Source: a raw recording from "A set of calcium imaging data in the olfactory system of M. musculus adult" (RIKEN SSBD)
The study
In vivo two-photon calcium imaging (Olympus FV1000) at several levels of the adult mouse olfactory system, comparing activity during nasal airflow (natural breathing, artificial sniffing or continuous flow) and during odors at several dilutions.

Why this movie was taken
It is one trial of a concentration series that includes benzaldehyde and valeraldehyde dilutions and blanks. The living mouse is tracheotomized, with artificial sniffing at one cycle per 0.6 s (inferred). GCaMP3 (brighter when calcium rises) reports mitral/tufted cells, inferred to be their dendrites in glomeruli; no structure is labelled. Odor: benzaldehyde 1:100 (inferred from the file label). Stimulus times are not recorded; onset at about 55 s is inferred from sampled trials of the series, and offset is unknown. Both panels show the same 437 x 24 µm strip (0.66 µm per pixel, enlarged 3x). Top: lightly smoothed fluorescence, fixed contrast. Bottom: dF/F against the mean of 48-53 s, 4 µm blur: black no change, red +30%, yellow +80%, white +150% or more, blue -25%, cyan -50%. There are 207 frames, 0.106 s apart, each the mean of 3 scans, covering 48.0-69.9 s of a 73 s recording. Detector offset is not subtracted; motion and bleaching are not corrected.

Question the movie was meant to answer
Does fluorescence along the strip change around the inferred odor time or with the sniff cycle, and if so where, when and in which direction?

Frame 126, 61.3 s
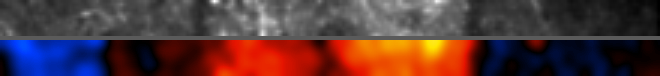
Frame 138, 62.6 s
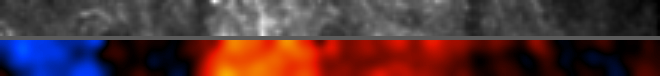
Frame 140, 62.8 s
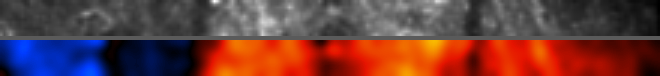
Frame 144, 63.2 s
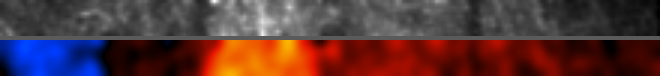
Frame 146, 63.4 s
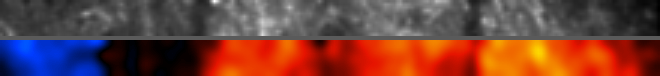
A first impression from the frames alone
A glomerulus suppressed early in the odor switches on about 6 s later and holds a plateau for at least 8 s. Seen: this block is about 10-13% low from 55.3 to 57 s, recovers to small sniff bursts, jumps to nearly +30% at 61.3 s, peaks near +57% at 62.0 s and is still near +40% at 69.9 s, always inside the same borders. The main benzaldehyde block starts to fade in the same second. From the notes: the rise also appears near 61 s at two weaker benzaldehyde dilutions, but not with valeraldehyde 1:300 or the blank. Inference: a sustained, odor-specific off-response or release from inhibition. It outlasts ordinary rebound, and the block goes on swinging with the sniff, so its dendrites keep receiving phasic input on top of the plateau. A slowly arriving contaminant or metabolite of benzaldehyde acting on this receptor is an alternative; enzymatic conversion of odorants in nasal mucus is known.

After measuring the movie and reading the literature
A glomerulus brightens further when benzaldehyde apparently stops
In 3 of 3 benzaldehyde trials from one mouse, one relay unit of the smell centre first dimmed, began to brighten while the odor was still on, stepped up when the odor apparently stopped, and stayed bright until the movie ended almost 9 seconds later.

What could not be tested comes first: odor duration was never varied, no valve trace exists, and sensory axons were not imaged. Offset timing is therefore inferred, and the cause is unknown.

Seen: in 3 of 3 benzaldehyde trials one block, 69 um across, dims at odor onset, rises and stays bright. At 1:100 it goes from -12% to a peak of +58% at 62.0 s and is near +30% at 68-70 s. Its borders, texture and sniff swing persist; drift, saturation and repeated frames do not explain it. Averaging three scans, smoothing and cropping limit timing and hide the end of the plateau, but could not make one block step alone.

The reader's 'switches on about 6 s later' needs narrowing. The block crosses baseline at 58.1-58.6 s, during the odor, and 37, 64 and 55% of its rise is complete before 61 s at 1:100, 1:300 and 1:900. A step beyond the ramp remains in 3 of 3: 52, 18 and 30%, against null maxima of 10, 9 and 8%. It coincides with the fastest fall of driven block D, at 61.14-61.25 s in 4 of 4 odor trials, hence probably odor removal. Its half-rise falls on the sniff peak predicted for each trial, and the level reached is the same at all doses (74-76% on the gray scale).

Neighbours differ. Block E's second burst is later at stronger doses (61.25, 61.78, 62.73 s), and block A resumes sniffing activity at about 62 s, 66-67 s, or not at all as dose rises. That is what lingering odor would give, and it could feed the tail here too.

Valeraldehyde (1 trial) suppresses the block more deeply, then lets it return only to baseline, so a dip followed by release does not suffice. I favour a slow benzaldehyde-dependent excitation partly hidden by odor-locked suppression (about 45%). Against it: the ramp-corrected step is not ordered by dose, it exceeds the valeraldehyde release at 1:100, and that release barely passes the null (20.7 against 18.7%). The blank is not silent: A and B change at onset, and B and D change slightly near 61.4 s. With one trial per dose and one mouse, odor specificity is only suggested.

Nearest known: offset excitation in juxtaglomerular cells, and 2% of responding glomerular regions (PMC3578271). Mitral cells occasionally show off-responses, and some M/T cells report decrements. What remains new is the ramp, step and equal sustained level in one glomerulus. The probable source paper could not be read and may plot this trace. It is a clean new case of a known kind.

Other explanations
1. Plain post-inhibitory rebound, about 8%. For: a dip precedes the rise. Against: deeper valeraldehyde suppression gives no overshoot (1 trial); recovery passes baseline about 2.5 s before offset; it is sustained.
2. Residual odor falling through C's effective range, about 20%. For: neighbours behave so: E's second burst has half-times 61.25/61.78/62.73 s from weak to strong dose, and A's sniff-locked activity returns at about 62 s at 1:900, 66-67 s at 1:300, and not by 69.9 s at 1:100. These also show that odor probably lingers, so it could feed C's tail. Against: C has no dose-dependent delay or final level.
3. Bulbar disinhibition or after-discharge, about 17%. For: C's recovery coincides with A's decline in the Bz trials. Against: D's slow decline at 1:100 is not the trigger; axons not imaged.
4. Fixed delay from onset, about 5%. For: all trials share one duration. Against: several glomeruli and two odors change at 61.0-61.4 s.
5. Artefact or valve/flow transient alone, about 5%. For: blank shows small changes near 61.4 s in B and D. Against: C itself does not step in the blank (excess 8.0%, null maximum 10.7%), and the 69 um borders stay fixed. gap1 also rises about 25%, probably scatter from C.

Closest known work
All opened at matching passages only, not read in full.
PMC3578271, nearest: juxtaglomerular neurons show OFF responses whose latency follows odor duration; 3% of responding cells and 2% of 91 responding glomerular regions were OFF; 4 of 7 inhibited neurons rebounded. Same: offset excitation and rebound in the glomerular layer. Differs: described as transient, mainly juxtaglomerular cells. Left as new here: in mitral/tufted signal (inferred label), a ramp during odor plus a step at apparent offset, with an equal sustained level at three dilutions.
PMC4219419: mitral cells occasionally show off-responses, none in almost 1000 tufted cell-odor pairs. Differs: cell bodies.
PMC6397952: some M/T cells respond to concentration decrements, scaling with step size. Differs: spikes per sniff; C's ramp-corrected step is not dose-ordered.
PMC8059884: suppressed MT calcium nearly always accompanies suppressed glutamate input; slow 'facilitating' rises and slow returns after offset exist. It makes a presynaptic origin of both components plausible.
PMC11908152: non-monotonic dose responses of MTC glomeruli through inhibition; relevant to E.
PMC3610170: apparent offset responses can follow sniff bursts in awake mice; sniffing here is periodic.
Patterson et al. 2013 (odor afterimage, recalled; cited) was not opened: a lead only, and it may narrow the novelty.

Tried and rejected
First drift script failed on a library argument, rerun in a check. An unlisted trial, number 27, could not be opened. Rejected or narrowed: 'switches on at offset' (37/64/55% of the rise precedes it); dose ordering of the step (gone after ramp correction); dose-ordered latency of C (sniff phase); decline of D as trigger (at 1:100 D falls over seconds while C jumps within about 0.3 s). Not established: odor specificity. The blank is not silent (A +22%, B -15% at 55.3-57 s, D about +10% after 61 s, a transient in C at ~55.5 s). Processing: movies are averages of 3 scans (0.106 s), smoothed, 8-bit and cut to 48.0-69.9 s. This limits timing to about one frame and hides the plateau's end and the earlier baseline; it cannot create a step in one block only. F0 from 48-53 s and the unsubtracted offset affect the percentages: decoded and gray-panel values differ (58% against 74% or more).

